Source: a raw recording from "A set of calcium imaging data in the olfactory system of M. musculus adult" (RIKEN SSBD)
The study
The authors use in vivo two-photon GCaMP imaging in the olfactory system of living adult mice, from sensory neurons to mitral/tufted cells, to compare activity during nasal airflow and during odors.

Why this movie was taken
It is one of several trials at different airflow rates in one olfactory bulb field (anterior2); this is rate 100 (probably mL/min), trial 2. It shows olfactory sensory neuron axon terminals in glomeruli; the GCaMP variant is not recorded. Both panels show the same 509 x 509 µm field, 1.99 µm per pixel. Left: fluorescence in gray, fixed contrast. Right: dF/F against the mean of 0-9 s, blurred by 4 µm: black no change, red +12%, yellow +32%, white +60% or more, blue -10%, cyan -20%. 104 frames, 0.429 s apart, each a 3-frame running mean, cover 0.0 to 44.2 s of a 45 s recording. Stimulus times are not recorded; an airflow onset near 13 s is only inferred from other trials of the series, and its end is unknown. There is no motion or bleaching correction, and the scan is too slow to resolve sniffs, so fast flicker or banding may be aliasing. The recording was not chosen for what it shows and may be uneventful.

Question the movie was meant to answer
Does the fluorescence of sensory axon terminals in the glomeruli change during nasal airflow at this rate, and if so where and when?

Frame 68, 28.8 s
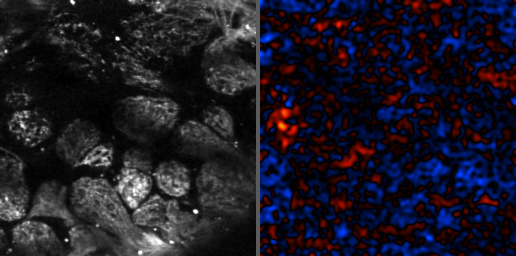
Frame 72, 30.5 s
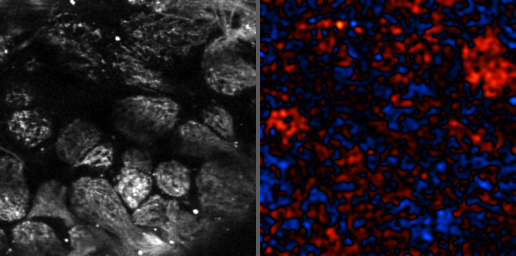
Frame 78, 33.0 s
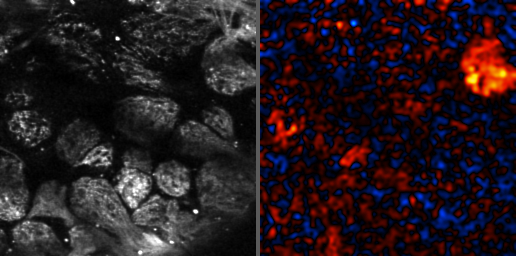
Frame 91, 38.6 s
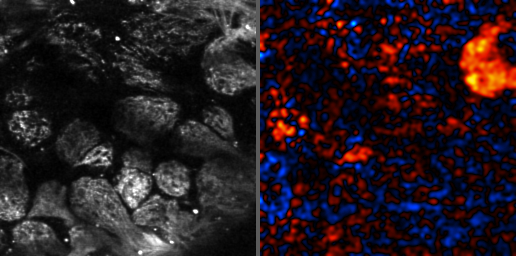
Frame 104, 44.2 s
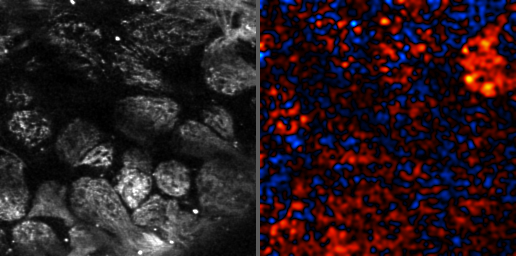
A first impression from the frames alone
One glomerulus loads with calcium only after the airflow-driven channels have fallen, then stays loaded for more than 10 s. Seen: the terminals begin to rise near 29 s, about 15 s after the first responses and 4-5 s after the driven channels start to fall. They reach about 16% near 35 s and are still near 10% at 44.2 s. The rise stops at the glomerular border and neighbours do not share it, so focus or movement explains it poorly. Known: sensory terminals are usually described as driven during a stimulus; rises after it are less expected. Inference: this could be a response to airflow ending, return of ambient odor or still air after clean flow, release from presynaptic inhibition, or slow delivery. The long plateau suggests continuing calcium entry rather than a brief off-burst. It recurs in two of five other trials of this field, so it is not obligatory.

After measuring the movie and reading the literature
One smell-input cluster brightens after the airflow stops
In a living mouse, the nerve endings of one cluster in the smell centre slowly brighten about when the airflow seems to stop and stay bright for several seconds or more, clearly in three of six recordings, all with gentle flow; the cause is unknown and the time of the stop was not recorded.

The end of flow was not recorded and no trial lacks flow, so the link to airflow ending is inferred and its mechanism untested.

Each glomerulus collects the axon endings of sensory neurons that share one odorant receptor, so a change confined to one glomerulus points to one receptor type. Here one large glomerulus at the upper right stays unexcited while air flows and brightens afterwards, clearly in three of six trials.

The observation holds. Decoded from the colour panel, the signal is 5-7% below baseline while other glomeruli respond, peaks at 18.5% at 35.2 s and is still 12.8% at 42-44 s. The gamma-corrected gray image gives about 33% and 22%, so the direction is firm and the size is not. Movement is at most 0.2 pixel, the fine texture scales up unchanged (r 0.976), and the rise is 29-32% against each of six other glomeruli. Neither the three-frame mean nor the blur could make a hump this long or this confined.

Two points need correcting. The rise has its kink at 26.4-27.3 s, near the half-fall of the top patch at 26.2 s, not at 29 s. And it is a slow hump with a long tail rather than a plateau, after a small suppression mostly shared with neighbours.

Of five other trials, the rise recurs at rate 50 (+59%) and in a second trial at 100 (+30%), with kinks near 26 s. It is weak at 200 and absent at 300, and in the remaining trial at 100 the glomerulus merely recovers from a 16% suppression.

Some measurements speak against a simple end-of-flow response. At rate 200 the top patch falls by 23.2 s, yet the weak rise begins near 28 s. In one trial the glomerulus was already elevated and falling before flow, so earlier or spontaneous activity cannot be ruled out. A fixed delay from flow onset fits as well, and another glomerulus keeps 17% after flow at rate 300.

The cause is open. Rebound fits poorly, because the most suppressed trial of the gentle ones shows no rise. A ligand accumulating in still air after gentle flow fits the slow rise and rate trend, but not the lower level before flow. Breathing or pressure remains possible; the nearest known work reports pressure-sensitive sensory glomeruli in the lateral bulb, tied to vacuum onset. What is left as new is a slow, lasting rise, larger after weaker flow, where a recent paper says sensory activity largely ceases after odour offset.

The source paper, probably Iwata and colleagues 2017, could not be read, and its Fig. 1D may plot this trace. All this is one field, probably one animal, with rate possibly confounded with trial order. No-flow trials, varied flow duration, valve and breathing records, and filtered air would decide it.

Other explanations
1. Rebound after suppression by airflow (about 15%). For: the glomerulus is mildly suppressed in flow. Against: -16% specific suppression gives no rise, -3% gives +30 to +59% (n = 6 trials); the bottom glomerulus, suppressed by about 27%, overshoots by only about 7% here.
2. Breathing change or pressure step at flow end, on a mechanically sensitive receptor type (about 20%). For: pressure-sensitive sensory glomeruli are published. Against: the rise grows for about 8 s and is smaller after stronger flow. No breathing trace.
3. Release from presynaptic inhibition (about 10%). For: it acts on terminals. Against: other driven glomeruli show only small late levels (5-8% here), but the striated one keeps +17% in 300_4 and +16% in 50_2, so lasting post-flow signals are not wholly unique to the target. No drug data.
4. Late delivery of something the flow started, about 12-13 s after onset (about 5%). For: equal timing in three trials. Against: stronger flow should bring more and sooner.
5. Spontaneous bouts (about 7%). For: 3 of 6 trials only, and the falling baseline in 100_1. Against: five of six pre-flow baselines are flat (control-subtracted -2.3 to +3.3%), and the three positive kinks lie within about 0.8 s of one another.
6. Focus, movement, blood volume or display artefact (about 3%). Against: checks. The movie's 3-frame mean can shift an onset by about 0.4 s but cannot make a hump of over 10 s; the colour blur is 4 um against a glomerulus of about 80-100 um; the hump is in both panels.

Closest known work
PMC6768483 (Baker 2019, opened): nearest. Sensory glomeruli of the lateral mouse bulb respond after odour removal, at vacuum onset, and in ventral ones with clean air too; ascribed to pressure drop and said to be lacking dorsally. Same: some sensory glomeruli are more active after a flow or odour change than during it, depending on flow rate. What is left as new: a slow rise of about 8 s with a long tail in one glomerulus of 3 of 6 trials, larger after weaker flow, near the inferred end of flow, not at vacuum onset.
PMC13066794 (opened in passages): long OFF responses in mouse mitral/tufted cells; states that sensory neuron activity largely ceases after odour offset. Different: output cells, odour, circuit inhibition proposed.
PMC13116878 (opened in passages): basal glomerular activity depends on nasal airflow; about half of glomeruli airflow-responsive. Passages read describe no post-flow rise.
PMC7335155 (opened in passages): sensory glomeruli can show inhibitory responses; no rebound in the passages read.
PMC12506969 and PMC3027679 (opened in passages): airflow discrimination and flow-rate effects; no sensory-terminal off response in the passages read.
PMC3626767 (opened in passages): flow rate and retronasal sensory input; no off response in the passages read.
PMC5676773 (not opened; abstract): odour-evoked inhibition of fly sensory neurons.
PMC5960692 (not opened; abstract): odour-specific post-stimulus responses in fly sensory axons.
PMC7444328: could not be opened.

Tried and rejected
Drift and focus: registration, sharpness, pixel scatter; rejected. Field-wide brightness change: present in 100_3 at 8-12 s and as a shared dip in flow, but control subtraction removes it without removing the late rise. A 4-5 s delay after the driven channels: shorter at the fitted kink in three positive trials. Simple rebound: sizes go the wrong way. A plateau proving continued influx: the signal declines from its peak (gray 33 to 22%), so it is a slow hump; indicator decay alone is unlikely to explain the tail, since the driven top patch falls within 2-4 s. 'No spontaneous activity in any baseline', as I first wrote: withdrawn, since 100_1 has a falling baseline. Kink fits in 100_1 and 300_4 are not usable for timing. Trial 50_4 was not opened (five-movie limit). The last search was refused.

